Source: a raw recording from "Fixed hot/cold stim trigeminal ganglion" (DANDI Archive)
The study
Larval zebrafish are imaged by two-photon microscopy while flowing water is warmed and cooled in a fixed sequence, to study how trigeminal ganglion neurons (somatosensory neurons of the head) respond to hot and cold. The description also names the lateral hypothalamus.

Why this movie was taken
It is one of several planes from fish 97 (index 3), each with its own run; it was not chosen for what it shows and may be uneventful. The larva is 6 days old, nac -/-, Elavl3-H2B:GCaMP6s: a calcium indicator in neuronal nuclei, brighter as calcium rises. The plane is aimed at the trigeminal ganglion but may include neighbouring brain and ganglia; no structures are labelled. Single grey panel, 0.434 µm per pixel (about 167 µm wide), 198 frames, 0-1073 s, 13 raw frames (5.4 s) averaged per frame, so brief events are blurred. Lightly smoothed, fixed contrast, no motion or bleaching correction; sideways or depth shifts can mimic activity. Water temperature, roughly linear between points: 0 s 24.8 °C, 79 s 19.1, 116 s 25.2, 137 s 24.1, 174 s 30.4, 196 s 28.6, 225 s 33.4, 305 s 32.1, 344 s 29.0, 419 s 18.7, 498 s 18.3, 544 s 24.8, 624 s 25.2, 666 s 31.6, 734 s 31.9, 808 s 25.8, 868 s 24.4, 925 s 18.7, 972 s 18.3, 1023 s 28.4, 1053 s 25.3, 1073 s 30.9.

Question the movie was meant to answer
Does nuclear fluorescence in this plane change with warming or cooling, where and when, and can any change be told apart from tissue movement?

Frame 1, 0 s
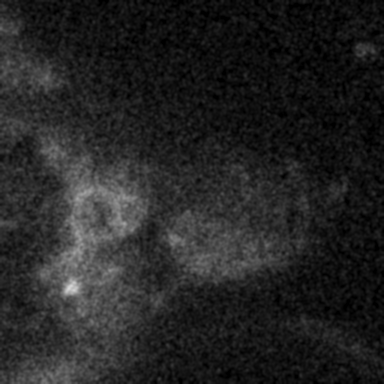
This plane passes through the head of a six-day-old zebrafish larva, where trigeminal sensory neurons normally turn skin temperature into spikes. Their peripheral endings lie in the skin, where thermosensitive channels depolarise them: TRPV1 is a candidate for heat, whereas TRPA1's thermal role in zebrafish is disputed, since one study found it needed for chemosensation but not thermosensation (cited in PMC6382835). Central axons carry the signal to the hindbrain, where circuits link it to swimming. Spiking opens voltage-gated calcium channels, and calcium reaching the nucleus brightens H2B-GCaMP6s. This nuclear signal rises and decays over seconds, so it suits slow thermal ramps better than single spikes. The sequence begins with cooling from 24.8 °C, then alternates warm and cold, which could separate cells tuned to heat, to cold or to the rate of change.

At this starting temperature most nuclei are dim and poorly resolved, consistent with low calcium, though expression and depth also set brightness. A compact cell group about 60 µm across, bounded by dark tissue, is a plausible ganglion, but its identity is unconfirmed. Beside it, a brighter band surrounds a dark centre in a ring roughly 20 µm wide, perhaps cells around a fibre bundle or cavity. One nucleus-sized spot below the ring is brightest; a single frame cannot say whether that cell is active or simply expresses more indicator.

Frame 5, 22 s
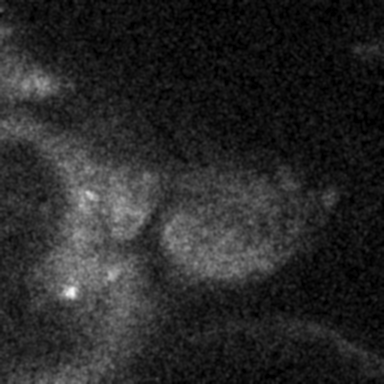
The head tissue is probably shifting through the focal plane at the start of the recording, so little here can be read as a cold response. The water has barely cooled, to about 24.3 °C, while the anatomy itself changes. The ring's dark centre narrows over the first 11 s, and by 22 s a rounded, cell-filled lobe lies there. The candidate ganglion gains a fuller, sharper oval outline over the same period, and it and the more distant cell group brighten together, as expected when tissue comes into focus. Settling of the mount or slow muscle tone could cause this drift; half a degree of cooling makes thermal contraction less likely.

Two small spots become distinct, one near the ring's former inner margin and one in the cell group below. They could be neurons activated by cooling, but nuclei entering focus are at least as likely. The brightest nucleus stays bright throughout and shows no sustained rise. The ring is therefore a poor landmark, and the dim nuclei at 0 s may have reflected depth more than low calcium.

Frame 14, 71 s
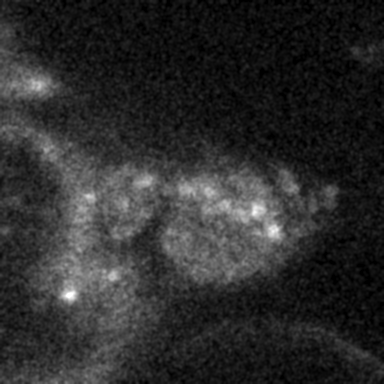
A subset of neurons in the candidate ganglion probably raises its calcium as the water nears its first cold point. An irregular band of nuclei across its upper half brightens faintly by 54 s (about 21.6 °C), clearly by 65 s and further by 71 s (about 19.9 °C), while the lower half stays dim. The ganglion's lower outline and the brightest nucleus hold their positions, which favours activity over sideways movement. Cooling was slow until 30 s and then about four times faster (0.1 °C/s), so the onset fits either a cold threshold near 21-22 °C or a delayed response to the faster rate; slow nuclear calcium signals add some lag to both.

Depth drift is not excluded: nuclei at the ganglion's outer tip also sharpen, and the upper half was indistinct at 22 s. In the neighbouring lobe, one spot appears at 38 s and another dominates from 54 s, which could be either process. Cells in the more distant group brighten more gradually over the same interval, an earlier and slower change than that in the ganglion. The two spots noted at 22 s barely change, supporting entry into focus. Dimming on rewarming and recurrence in the next cold would support cold sensing.

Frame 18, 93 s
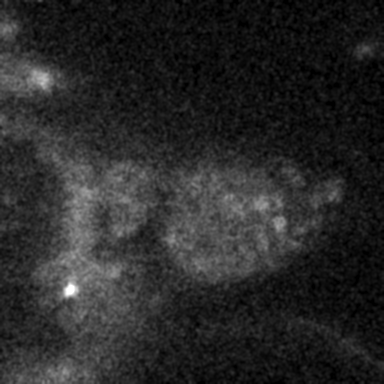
Cold-driven calcium in the upper-half neurons of the candidate ganglion is probably falling as the water rewarms. Several of these nuclei, especially those toward the outer tip, brighten further to a peak at 76-82 s, around the 19.1 °C minimum. They begin to dim by 87 s (about 20.9 °C) and have mostly faded by 93 s (about 22.1 °C). The outermost nucleus of the band remains the most visible, while those at the opposite end lose definition first, perhaps reflecting different sensitivity or adaptation. The lower half dims too, by roughly a third from 71 to 93 s, so part of the loss is displacement, but the bright nuclei lose much more.

This fulfils the first prediction of cold sensing. The loss of drive could reflect warming above a threshold near 20-21 °C or the reversal to warming itself; slow nuclear decay blurs the distinction. The dominant spot in the neighbouring lobe also fades by 87 s and may belong to a similar cell. Cells in the more distant group instead remain bright through 93 s, so their cold signal, if it is one, outlasts the reversal.

Drift still contributes: the tissue shifts by about a micrometre and neighbouring structures change focus, so recurrence in the next cold remains the stronger test.

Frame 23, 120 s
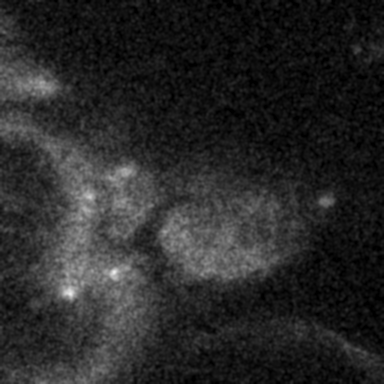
Cold-driven calcium in the candidate ganglion probably finishes falling, and the tissue then moves through the focal plane, as the water warms from 22.1 to about 25 °C. The banded upper-half nuclei lose their last definition by 98-103 s, when the ganglion is still at nearly the depth it had at the cold peak, so the fading is not mainly displacement. The reshaping comes later, from about 109 to 120 s: the ganglion's upper part becomes a faint haze, and the lower part emerges as a smaller, smooth oval. Falling calcium would dim nuclei without reshaping the organ, so that change is movement.

Other cells change alongside the movement. The long-bright nucleus weakens by 120 s, while a neighbour in the same cell group brightens steadily from 109 s, and spots appear in the adjoining lobe and band. Warm-activated neurons could do this, but cells entering focus explain it more simply. One nucleus beyond the ganglion's outer tip remains visible after its companions vanish. The more distant group stays bright until about 103 s and then fades gradually, perhaps a slower loss of cold drive.

Such drift could recur in the next cold, so recurrence alone cannot settle the matter; nuclei must brighten while neighbours at the same depth stay unchanged.

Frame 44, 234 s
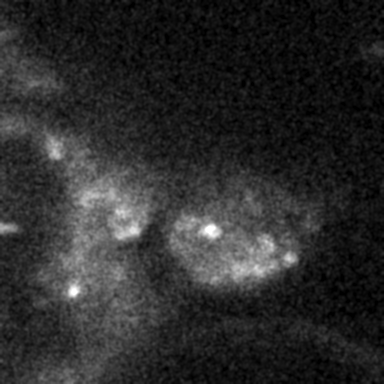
Neurons in the candidate ganglion probably respond to strong heat rather than mild warming. From 120 to 174 s, as the water warms to 30.4 °C, the ganglion keeps its smooth oval form and shows no clear activation. A nucleus near its inner end flashes at 190-196 s (29.0-28.6 °C) and is back near baseline by 201 s with the tissue in place, a brief, isolated calcium rise. A more central nucleus flickers weakly at 190-206 s. By 234 s, just past the 33.4 °C peak, that central nucleus shines intensely, along with a cluster along the lower outer margin, both within one 5.4 s step. Heat-gated channels recruiting high-threshold cells could explain this, but so abrupt and shared a rise could also accompany a movement of the larva.

The response is not confined to the ganglion. Cells at the centre of the neighbouring lobe brighten gradually from about 218 s, before that step, as expected of a graded heat signal. The tissue does shift by 1-2 µm at 234 s, and a formerly visible nucleus in the cell group below is lost, so the plane moved too, perhaps with a heat-evoked movement. The long-bright nucleus stays visible, yet depth change could still reveal new cells. Whether these nuclei dim while the new outline holds will help separate the two.

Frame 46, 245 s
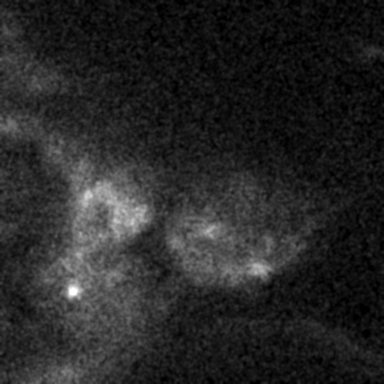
The tissue has moved again, and this probably explains much of the dimming in the candidate ganglion, although the water has also cooled about 1 °C from its peak, to 32.4 °C. The central nucleus drops sharply by 240 s and is a faint patch by 245 s, while most of the lower outer cluster and the nucleus at its tip also dim. Over the same two frames the neighbouring lobe again opens into a ring around a dark centre, as at 0 s, and the surrounding tissue changes more than at any time since the start. One nucleus on the lower outer margin stays relatively bright, so it is a candidate for a longer-lasting response.

The outline test proposed at 234 s is therefore inconclusive. Falling calcium may contribute, particularly if the lower outer cells fired briefly as the larva moved. The long-bright nucleus dims at 240 s and recovers by 245 s, whereas the central nucleus does not, but tissue tilt could produce the same difference. Cells around the lobe's dark centre remain brighter than before the heat, so heat drive has not simply ended.

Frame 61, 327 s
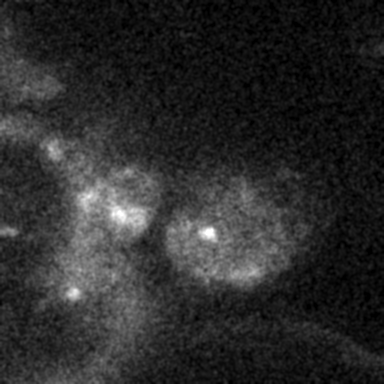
The central ganglion neuron probably keeps its calcium raised during sustained warmth, so the dip at 240-245 s was mostly a loss of focus. Its nucleus is fully bright again by 250 s and stays so through 327 s, while the water holds near 32.1 °C and then slips to 30.9 °C. At 174-212 s the surrounding tissue looked much the same and this nucleus was absent or weak, so depth alone is an unlikely explanation. A threshold above about 30 °C, slow calcium decay or heat sensitisation could explain why it now stays on at a temperature that left it silent on the way up.

The strongest heat-associated change is in the neighbouring lobe, where a compact group of cells at its centre brightens further by 277 s and holds through 327 s. These cells give a steadier signal than the ganglion's lower outer cluster, which fades to a diffuse patch by 300 s and may adapt. Small nuclei near the ganglion's outer margin, clearest at 272 s, also disappear. The nucleus near the ganglion's inner end flashes once more at about 316 s, as it did at 190 s, without any matching thermal event, so it is probably spontaneously active.

Depth still changes somewhat: the lobe becomes rounded and the long-bright nucleus weakens by 327 s. The coming cold should dim the central neuron while nearby tissue stays in focus.

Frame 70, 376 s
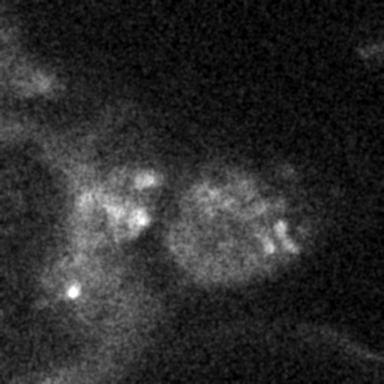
Neurons at the candidate ganglion's outer tip are probably raising their calcium as the water cools from 30.9 to 24.2 °C, while the heat candidate switches off. The central nucleus drops sharply by 338 s (about 29.6 °C) and is lost by 349 s, as predicted, with the ganglion's inner and lower borders nearly in place. The lower outer cluster outlasts it, fading by 359 s. One outer-tip nucleus appears by 332-338 s, a companion by 343 s and a third by 370 s. The upper half also brightens by 370 s, recalling the first cooling.

If these are cold cells, they respond well above 20-21 °C, so a fixed threshold there now looks unlikely. Sensitivity to cooling from an adapted warm state, or to the rate, which rises from about 0.11 to 0.15 °C/s after 344 s, fits better.

The warm cells of the neighbouring lobe behave differently from the central neuron: they stay almost fully bright to 376 s, although the water is now below the starting temperature. Their calcium may be slow to clear, or they may signal something other than heat itself. A separate nucleus at the lobe's upper edge brightens from 359 s alongside the cooling cells. Depth change could still swap some nuclei, since the long-bright nucleus strengthens, but it would not readily dim one cell and brighten several others within a steady outline.

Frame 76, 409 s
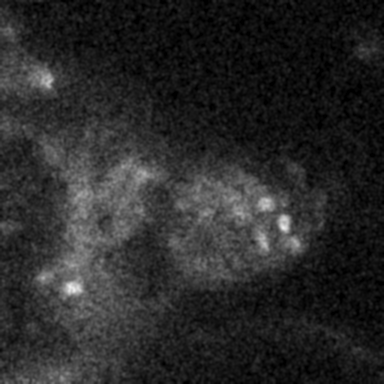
Neurons at the candidate ganglion's outer tip probably keep their calcium raised as cooling deepens from 24.2 to 19.7 °C, and at least one more cell joins them. A nucleus at the outer end of the upper-half band becomes distinct by 387 s (about 22.5 °C) and stays bright. The strongest tip nucleus and its two companions persist throughout, so this is not just a transient response to the onset of cooling. Steady cooling still cannot separate sensitivity to temperature from sensitivity to rate. Cells in the more distant group begin to brighten too, as they did in the first cold.

The warm cells of the neighbouring lobe finally fade, steeply after 386 s, and a small dark centre emerges by 398 s. They have probably lost their warm drive after a long delay, but depth change contributes, especially at the end: the long-bright nucleus broadens and dims by 409 s, as a neighbour appears. During the first cooling this lobe filled in, whereas now it opens, so a simple repeat of the same temperature-linked drift looks less likely. Outer-tip brightening in both coolings therefore favours cold-driven activity, although the individual nuclei cannot be matched with certainty.

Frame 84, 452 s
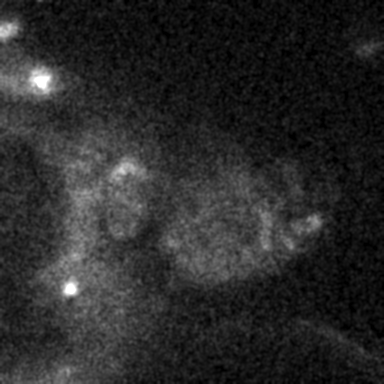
Many of the outer-tip neurons are probably losing calcium because cooling has stopped, even though the water stays cold (18.7 °C at 419 s, about 18.5 °C at 452 s). The nucleus at the outer end of the upper-half band fades by 425 s, and the strongest tip nucleus drops sharply by 430 s and is almost gone by 436 s. If this is activity, these cells signal cooling itself or adapt quickly to cold; in mammals, cold receptors adapt partly through calcium-dependent desensitisation of TRPM8 (PMC4591370). My account of persistent firing at 409 s therefore holds only for the ramp.

One nucleus further out appears at 425 s and remains through 452 s, making it a candidate for a later or sustained cold response, while the two companions fade more slowly. The clearest sustained response lies outside the ganglion: nuclei in the more distant group brighten steadily as the cold is held and are intense by 452 s. The same group had begun to rise during the ramp and rose in the first cold, and it brightens in cold in neighbouring planes of this larva, so it is probably a tonic cold population.

Displacement complicates the middle of this interval. Around 419-436 s the tissue is shifted by up to about 2.5 µm, the whole ganglion dims, and the long-bright nucleus gives way to its neighbour before returning sharply at 447 s. Most of the tip cells stay dim after it returns, which favours a real loss of calcium.

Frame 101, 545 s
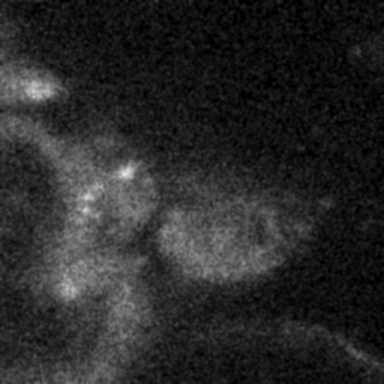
Cells in the more distant group probably give a tonic cold response: they stay intensely bright throughout the hold near 18.3-18.5 °C, when cooling rate cannot drive them, and decline on rewarming, slightly by 528 s (about 22.6 °C) and clearly by 545 s (24.8 °C). A few neurons near the candidate ganglion's outer tip follow a similar course more weakly. The outermost nucleus stays visible through the hold, and one slightly further in becomes compact and brighter by 485 s. Both remain visible at 512 s (about 19.6 °C), weaken by 528 s and are essentially lost by 545 s. My rate-signalling account at 452 s therefore does not fit every cell.

Tissue displacement contributes to that final loss in the ganglion. As in the first rewarming, the ganglion becomes a smaller, smooth oval near 25 °C, the long-bright nucleus weakens, and spots emerge in the adjoining band, so a drift linked to rewarming does repeat. The neighbouring lobe fills out gradually, and its main spot stays bright across both hold and rewarming, so that spot does not track temperature closely.

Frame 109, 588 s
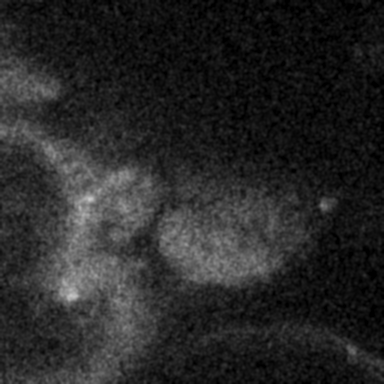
Most neurons in the candidate ganglion are probably at a low-calcium baseline, because the water holds near 25 °C (24.8-25.0 °C) and gives neither cold nor heat drive. The ganglion keeps its smooth oval form, and no nucleus within it stands out, as in the first return to this temperature.

The distant group has lost most of its cold-associated brightness by 561 s and stays dim, as expected once tonic cold drive ends.

One cell just beyond the ganglion's outer tip departs from the baseline: its nucleus is faint at 545 s, clearer by 561 s and compact and bright by 583-588 s. It could be active at neutral temperature, but slow entry into focus is equally plausible. If it is the outermost cell I called a sustained cold responder at 545 s, this recovery argues against cold selectivity.

The neighbouring lobe's main spot fades steadily, and the long-bright nucleus recovers only slightly. With temperature nearly constant, continued tissue settling after the ramp probably explains some of this, although slowly falling calcium could contribute to the dimming. Depth drift therefore need not track temperature closely.

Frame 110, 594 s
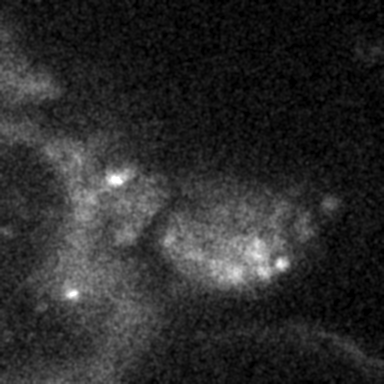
Many neurons in the candidate ganglion probably raise their calcium together, but temperature is unlikely to be the trigger because the water stays at about 25.0 °C. Within one 5.4 s step, clustered nuclei across the lower outer part brighten strongly, roughly doubling the light from that region, along with one at the lower outer margin, while the upper half changes much less. A nucleus at the upper edge of the neighbouring lobe also becomes intensely bright. The central heat candidate does not join in.

The larva may have made a spontaneous movement: the ganglion's outer part shifts by about 2 µm, and the long-bright nucleus sharpens. Trigeminal ganglia contain touch-sensitive neurons, so skin strain against the mount could excite them, though I cannot see a movement directly. Tilt could instead bring bright nuclei into focus, but the tissue outside the ganglion and lobe is hardly altered from 588 s and the outlines hold, which favours calcium.

The lower outer cluster resembles the one at 234 s, so my heat-gated explanation for that group's sudden onset is weakened; movement may have driven it then too.

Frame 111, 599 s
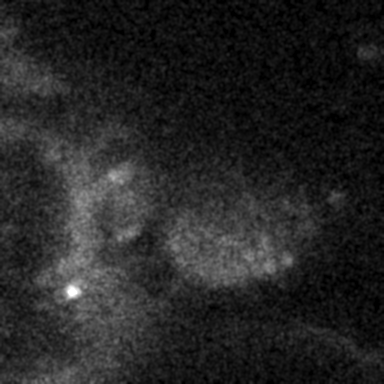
Tissue displacement probably explains much of this sudden dimming, but not the brightening at 594 s, which came before the anatomy changed. The clustered nuclei in the lower outer part of the candidate ganglion lose about nine-tenths of their gain in one 5.4 s step. That is faster than the brief calcium rise at the ganglion's inner end at 190-201 s, which took two frames to subside with the tissue in place. The anatomy changes now: the ganglion's upper half turns hazy, the neighbouring lobe partly opens around a dark gap and its bright nucleus fades, while the long-bright nucleus stays intense and becomes rounder. The marginal nucleus and the cell beyond the outer tip both shift outward by about 3 µm.

The simplest sequence is a movement of the larva, a shared burst of sensory firing, then a displaced plane that cuts off the decaying signal. In neighbouring planes of this larva, similar bursts in the same part of the ganglion decay over two or three frames. A few marginal nuclei here remain faintly visible, consistent with residual calcium. Water stays near 25.0 °C, so temperature explains neither change. The cluster's fading at 240-245 s also came with the lobe opening into a ring, so the onset at 234 s may have had the same cause.

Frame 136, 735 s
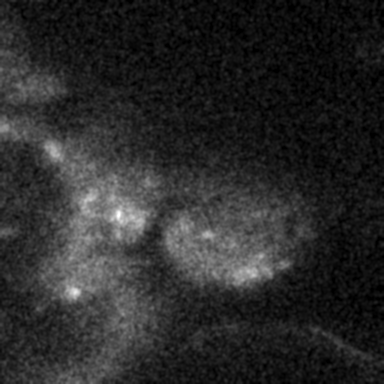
Neurons in the candidate ganglion's lower outer cluster probably raise their calcium with heat and keep it raised. The ganglion is still nearly uniform at 643 s (about 28 °C), but this cluster brightens by 664 s (about 31.3 °C), strengthens by 692 s and stays bright through 735 s, while the water holds near 32 °C. The inner and lower borders barely move, so this gradual, sustained return is a heat response distinct from the brief bursts at 234 and 594 s, even if some of the same cells take part in both.

The warm cells at the centre of the neighbouring lobe return as well, rising from about 700 s and strong by 735 s, and a nucleus in the adjoining band brightens by 735 s, as lobe and band did in the first heat. The central ganglion nucleus is much weaker than before: it is visible at 708 s, dims and is distinct again at 735 s. A changed plane or incomplete recruitment could explain that.

The nucleus near the ganglion's inner end flashes at 615 s, at about 25 °C, and again at 718 s, each time for only a few frames. Its flashes at very different temperatures mark it as spontaneously active rather than thermal. Drift remains possible: the cell beyond the outer tip comes and goes. The coming cooling should dim the cluster if heat drives it.

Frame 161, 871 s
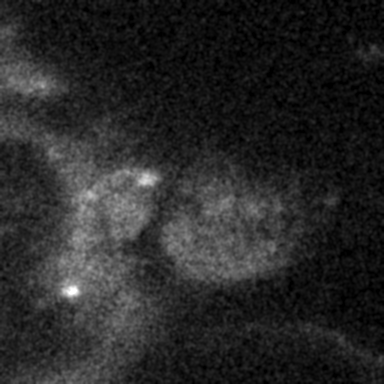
Neurons at the candidate ganglion's outer tip and upper half probably respond to active cooling, while the heat-associated cells lose their drive at different speeds. First, at 740-751 s, the lower outer cluster brightens sharply and the tissue shifts by about 1.5 µm, resembling the bursts at 234 and 594 s. By 757 s (about 30.7 °C) the central nucleus is lost and the cluster has mostly faded; the prediction at 735 s is met, although the movement confounds its timing. Outer-tip nuclei have appeared by then, and more upper-half nuclei join them by 779-806 s (28.7-26.0 °C). Once cooling slows about fourfold after 808 s, the strongest tip nucleus drops away by 828 s and the band becomes diffuse by 850 s, although the water continues to cool slightly.

Activation well above 21 °C and loss at lower temperatures argue against a fixed cold threshold. Rate, or contrast with an adapted warm state, fits better, as in the second cooling.

The warm cells at the centre of the neighbouring lobe again outlast the heat: they stay bright to about 806 s and fade by 838-850 s, near 25 °C. This delayed decline repeats the earlier one while the ganglion's inner and lower borders change little, so it is more likely falling calcium than drift. A nucleus at the lobe's upper edge strengthens and stays bright at 871 s under slow cooling, so it is not following rate.

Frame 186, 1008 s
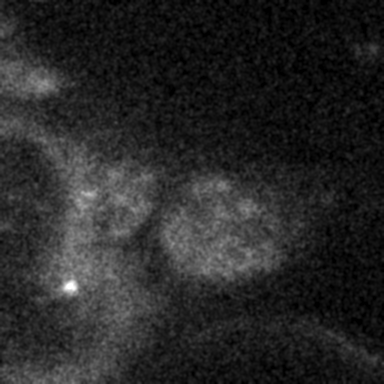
Neurons in the candidate ganglion's upper half probably signal active cooling again. Several clusters are bright by 888-893 s (about 22 °C), 20-25 s after cooling steepens, and remain so at 915 s. They dim by 937 s, though the water is still near 18.6 °C, as expected of a rate-driven or adapting response; the adaptation is incomplete, because some stay above baseline until rewarming. The lower border and long-bright nucleus hold steady, which favours activity over drift. Nuclei on the lower outer margin also brighten at 888-893 s, so that region is not purely heat-selective.

A different population reports sustained cold. A nucleus in the more distant group brightens from about 900 s, is intense through the hold and fades by 1008 s, when the water has reached 28.0 °C. That group brightened in both earlier colds as well, so its tonic response is the most reproducible in the plane. Two outer-tip nuclei persist to 964 s.

Displacement clouds the ganglion's losses on rewarming, when it again becomes a smaller oval. The neighbouring lobe's upper-edge nucleus dims and recovers during steady cooling, so it follows neither temperature nor rate.

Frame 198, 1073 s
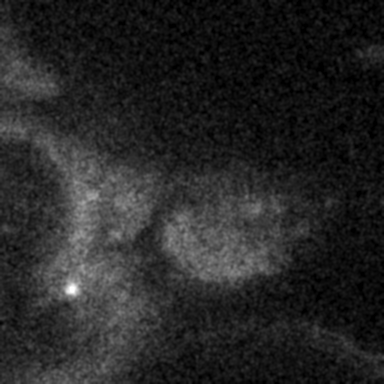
Tissue displacement probably dominates this last interval, and the final cooling gives only weak support to rate coding in the upper-half neurons. By 1013-1019 s several nuclei in the candidate ganglion's upper half, and one beyond its outer tip, stand out although the water has levelled off near 28.3 °C after very fast warming. The long-bright nucleus drops at the same moment, and the tissue shifts in depth as it did in the earlier rewarmings, so cells entering focus are the likeliest cause. The spots weaken by 1029 s and are lost by 1040 s, even though the water begins to cool at about 0.1 °C/s, a rate that seemed to activate these cells earlier. A few upper-half and tip nuclei return only faintly at 1045-1056 s, near 25-26 °C, perhaps because the cells had not adapted to warmth.

By 1073 s (30.9 °C) the lower outer cluster and the lobe's warm cells are still not distinct. The cluster's earlier sustained response was clear only above about 31 °C, so high-threshold heat sensing remains plausible but untested here. Precise tuning is not secure without depth correction, yet the heat, cooling and tonic cold populations each changed at moments when the tissue around them looked much the same.

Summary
In larval zebrafish, trigeminal endings in the skin turn temperature into spikes, and the resulting calcium brightens H2B-GCaMP6s in the nucleus. This plane probably contains several thermal populations. In the first cooling, upper-half nuclei of the candidate ganglion brightened from 54 s, peaked at 76-82 s and faded by 93 s. In the first strong heat, a central ganglion nucleus stayed bright from 250 to 327 s and was lost by 349 s, a lower outer cluster brightened and then weakened, and warm cells at the centre of the neighbouring lobe stayed bright until about 386 s. Outer-tip nuclei appeared from 332-338 s and were strong at 409 s, but many faded once cooling stopped. A more distant group stayed bright through the cold hold instead. Lobe and cluster returned in the second heat, upper-half and tip cells at 757-806 and 888-915 s, and the distant group in the last cold.

Abrupt bursts in the lower outer cluster at 234, 594 and 740-751 s were accompanied or followed by tissue shifts, and the one at 594 s occurred at a steady 25 °C. No heat cells were distinct at 1073 s.

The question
Yes, in part. Nuclear fluorescence changes with temperature: the ganglion's lower outer cluster and the lobe's central cells in both strong heats (the central ganglion nucleus strongly only in the first), upper-half and tip nuclei during coolings (54-93, 332-425, 757-828 and 888-937 s), and the distant group in all three colds. Some of this can be told apart from movement. Cells changed two- to threefold between moments when the surrounding tissue matched closely: the central nucleus was bright at 285 s but absent at 381 and 844 s, and the upper-half cells were bright at 78 s but dim at 49 s. Cold-brightened upper-half and distant cells also recur in separate runs at other planes of this larva. Movement still accounts for the ring and lobe changes at 0-22 and 245 s, the reshaping after each rewarming, the sudden dimming at 599 s and probably the spots at 1013-1019 s. Precise thresholds and rate coding remain unresolved.

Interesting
First, cooling seems to engage two kinds of cell. Many upper-half and tip cells brighten while the water is still near 26-30 °C and fade when cooling stops or slows, whereas the distant group brightens gradually and stays bright throughout the cold. This resembles the dynamic and static parts of the mammalian cold-receptor response (PMC4591370), though here in different cells. Confidence is moderate for the tonic group and low to moderate for rate coding, since cooling after 1023 s evoked little. Varying ramp rate and hold time independently, with volumetric imaging, would test this.

Second, warm cells show history dependence. The central nucleus was silent at 30.4 °C on the way up at 174 s but bright at 30.9 °C at 327 s, and the lobe's warm cells outlasted the heat, fading only near 20-23 °C and then near 25 °C. Sensitisation, slow calcium decay or an input other than heat could explain this. Confidence is moderate that the delay is real and low for its cause; repeated identical heat steps with a calcium-independent nuclear label would help.

Third, the lower outer cluster shows both sustained heat responses and abrupt bursts linked to tissue shifts. Similar bursts occur at other times in neighbouring planes, so these cells may combine heat and touch or movement signals. Confidence is low to moderate; recording tail movements while applying local touch and heat could test it.

